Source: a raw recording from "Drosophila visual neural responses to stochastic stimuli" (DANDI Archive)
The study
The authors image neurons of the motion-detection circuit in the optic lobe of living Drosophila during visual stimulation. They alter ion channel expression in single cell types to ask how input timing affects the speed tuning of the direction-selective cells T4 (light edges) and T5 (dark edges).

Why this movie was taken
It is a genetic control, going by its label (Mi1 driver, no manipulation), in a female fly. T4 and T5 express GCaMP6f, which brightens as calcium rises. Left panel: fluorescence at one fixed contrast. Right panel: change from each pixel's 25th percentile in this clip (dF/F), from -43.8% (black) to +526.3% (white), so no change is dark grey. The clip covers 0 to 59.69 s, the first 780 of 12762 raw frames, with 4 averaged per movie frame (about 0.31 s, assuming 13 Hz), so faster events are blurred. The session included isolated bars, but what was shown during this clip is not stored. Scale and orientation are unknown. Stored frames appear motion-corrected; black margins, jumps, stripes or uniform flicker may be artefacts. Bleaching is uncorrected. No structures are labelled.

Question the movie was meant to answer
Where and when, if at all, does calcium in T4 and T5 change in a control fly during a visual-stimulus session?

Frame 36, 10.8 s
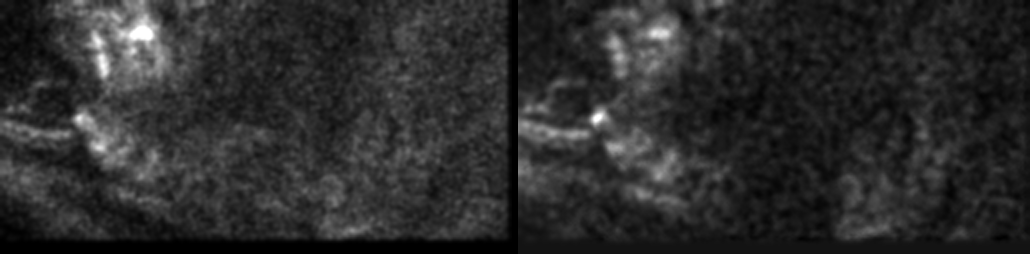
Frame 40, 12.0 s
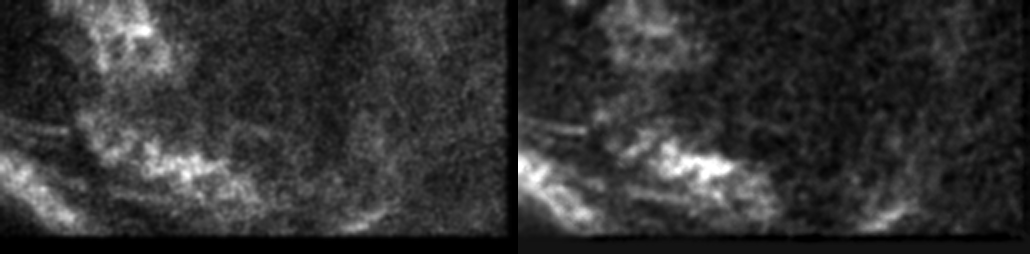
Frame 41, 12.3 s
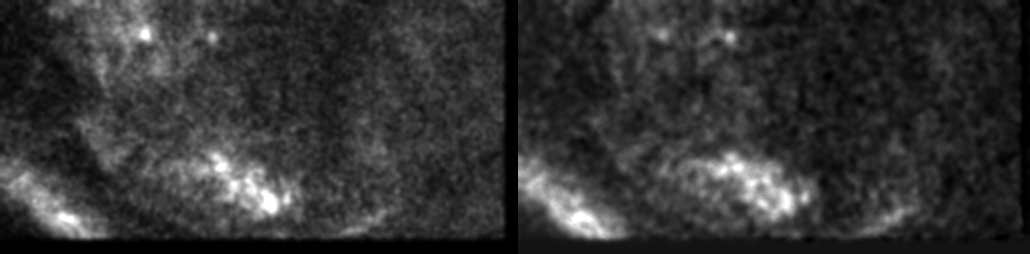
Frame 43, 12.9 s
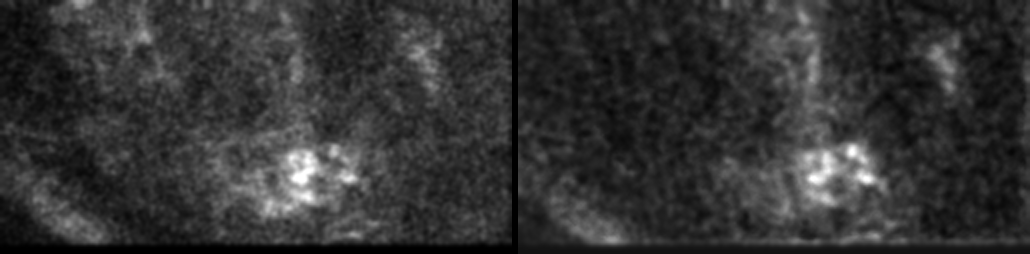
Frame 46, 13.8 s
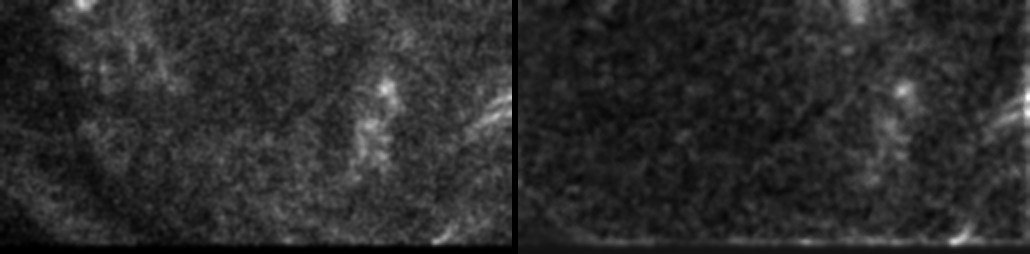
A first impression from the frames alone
Bouts about 12 s apart alternate between two response types, while wave direction reverses after each pair. Seen: waves are centred near 12, 25, 36 and 48 s, and a new bout begins at 57.5 s. The band across the gap and the far-end clumps join strongly at about 9-12, 35-36 and 58 s but not clearly in the bouts near 24 and 48 s. Direction runs away from the gap in the first two bouts and toward it in the next two. The four waves therefore look like a two-by-two set: two directions by two response types. Known: T4 and T5 respond to light and dark edges respectively. Inference: the second factor may be edge or bar polarity, with the band and far-end clumps dominated by one cell class; position, speed or size could be the factor instead. The notes treat the band's silence as an isolated oddity and do not link it to this alternation.

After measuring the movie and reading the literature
Motion cells answer alternating light and dark sweeps
Stray light in the recordings suggests that the fly's screen was swept bright and then dark in turn, first one way and then the other, and in this fly one strip of motion-sensing cells answered only the brightening sweeps, as the known split into light-edge and dark-edge cells predicts.

Three decisive tests could not be run: the stimulus script is not stored, no separate T4 and T5 drivers are available, and only 780 of 12762 raw frames are in the clip. Cell class, exact stimulus and the proposed 49 s repeat are therefore untested; the clip holds no complete repeat, and bout 5 resembles bout 1 here (r 0.52) but weakly in other flies.

What the movie does contain is a record of its own lighting. The background alternates between two levels, 8.9, 16.2, 8.5, 16.0 and 8.3 units in successive rests, rising in bouts 1, 3 and 5 and falling in 2 and 4. Five of six flies show this on the same clock. In four of them the rise is nearly equal in dim and bright tissue, as an added offset would be, whereas calcium would scale with expression. In rec_15983094 the rise is smaller in bright tissue, and rec_15982840 fails. I infer leaked screen light.

T4 is known to answer brightening and T5 darkening (PMC5582866). In this fly the bottom-left strip reaches dF/F 4.19 and 4.03 in the two full brightening bouts and 0.07 and 0.06 in the two darkening bouts, noise 0.14. It fits T4 dendrites, which is inference. Of four other flies measured, three favour both brightening bouts, but each also responds partly in one darkening bout, and the fourth lacks bout 1. Those boxes were hand-placed. Strict silence is thus seen in one fly.

Direction runs left to right in bouts 1 and 2 and back in 3 and 4. Over six flies 23 of 24 bouts have the expected sign; bout 4 of rec_15983094 does not. One of five quiet windows here gave -0.31, the others near zero.

Against the first reader: the far clump responds in both darkening bouts in 4 of 4 boxes, and the parallel band responds in bout 2 (1.13, noise 0.16). Preference over the whole field is only moderately consistent.

Could processing produce it? Averaging four frames blurs time but cannot alternate direction. The strip result survives without light subtraction, with three floors and with local baselines; saturation is at most 0.04% of its pixels. The image shifts up to 2.4 movie px, yet resting strip brightness around the silent bouts is steady. Excerpting does limit the repeat claim. A single optical plane means that structures are identified only by position.

PMC13211874 describes an ON/OFF edge probe at session start in another laboratory; a similar probe is plausible here. PMC9474608 could not be opened. The biology is already known; the claim kept is narrow: polarity of the sweep, in step with leaked light, best explains why the strip joins every other bout.

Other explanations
1. Position, speed or size is the second factor. For: script not stored, ramps differ between bouts. Against: the sign of the light change follows bout type in 5 of 6 flies. About 6%.
2. Shift in depth or sideways removes the strip in even bouts. For: resting image shifts up to 2.4 movie px and its correlation with the start falls to 0.76-0.89 after 16 s. Against: the strip's resting brightness near the silent bouts is unchanged (14.3 at 4 s; 13.8 at 20 s; 14.3 at 29 s; 14.2 at 44 s), it responds fully at 36 s between them, and all three thirds of the strip behave alike. About 2%. It could explain part of the mixed responses in other flies.
3. Stray light itself makes the strip response. Against: light is a step of about 6-8 units lasting about 10 s; the strip rises by over 50 units for 0.92 s at half height in both odd bouts. Under 1%.
4. Spontaneous waves or animal movement. Against: shared times and direction order across flies. Under 1%.
5. Processing artefact (frame averaging, dF/F baseline, excerpting): see full report. About 1%.

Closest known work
PMC5582866 (opened in passages), nearest for the biology: T4 answers brightness increments and has dendrites in the most proximal medulla layer, T5 decrements with dendrites in the lobula; neuropils are retinotopic; ON and OFF edges were used to measure direction selectivity. Same: the principle that explains the strip and the waves. Differs: recordings in the lobula plate, no strip-by-bout time course. Left as new: nothing biological.
PMC13211874 (opened), nearest for the protocol: T4/T5 recordings always started with ON and OFF edges in four directions, used to sort pixels by contrast and direction. Same: probe type. Differs: another laboratory, pseudorandom order; it is no evidence of what this session showed.
PMC8371135 (not opened; abstract): ON information reaches T5 through its inputs; may bear on mixed regions.
PMC5047565 (not opened; abstract): T4/T5 terminals and topographic map in the lobula plate.

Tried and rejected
The 49 s repeat: sequence matching was suggestive here, weak elsewhere, and one clip holds no second cycle. Bout 5 shows no clear left-right wave before the end (rho -0.24), so it may be a new direction; not decidable.
A whole-field split into odd and even pixels: preference agrees only moderately between bout pairs (r 0.08-0.58), so the two types are not a clean partition of the field.
Bout 5 map similarity: 0.84 with the 8.3 s onset but also 0.56 with 33 s, so it does not single out one earlier bout.
The light floor fails in rec_15982840. Strip boxes in other flies were placed by hand and their anatomy is not verified.

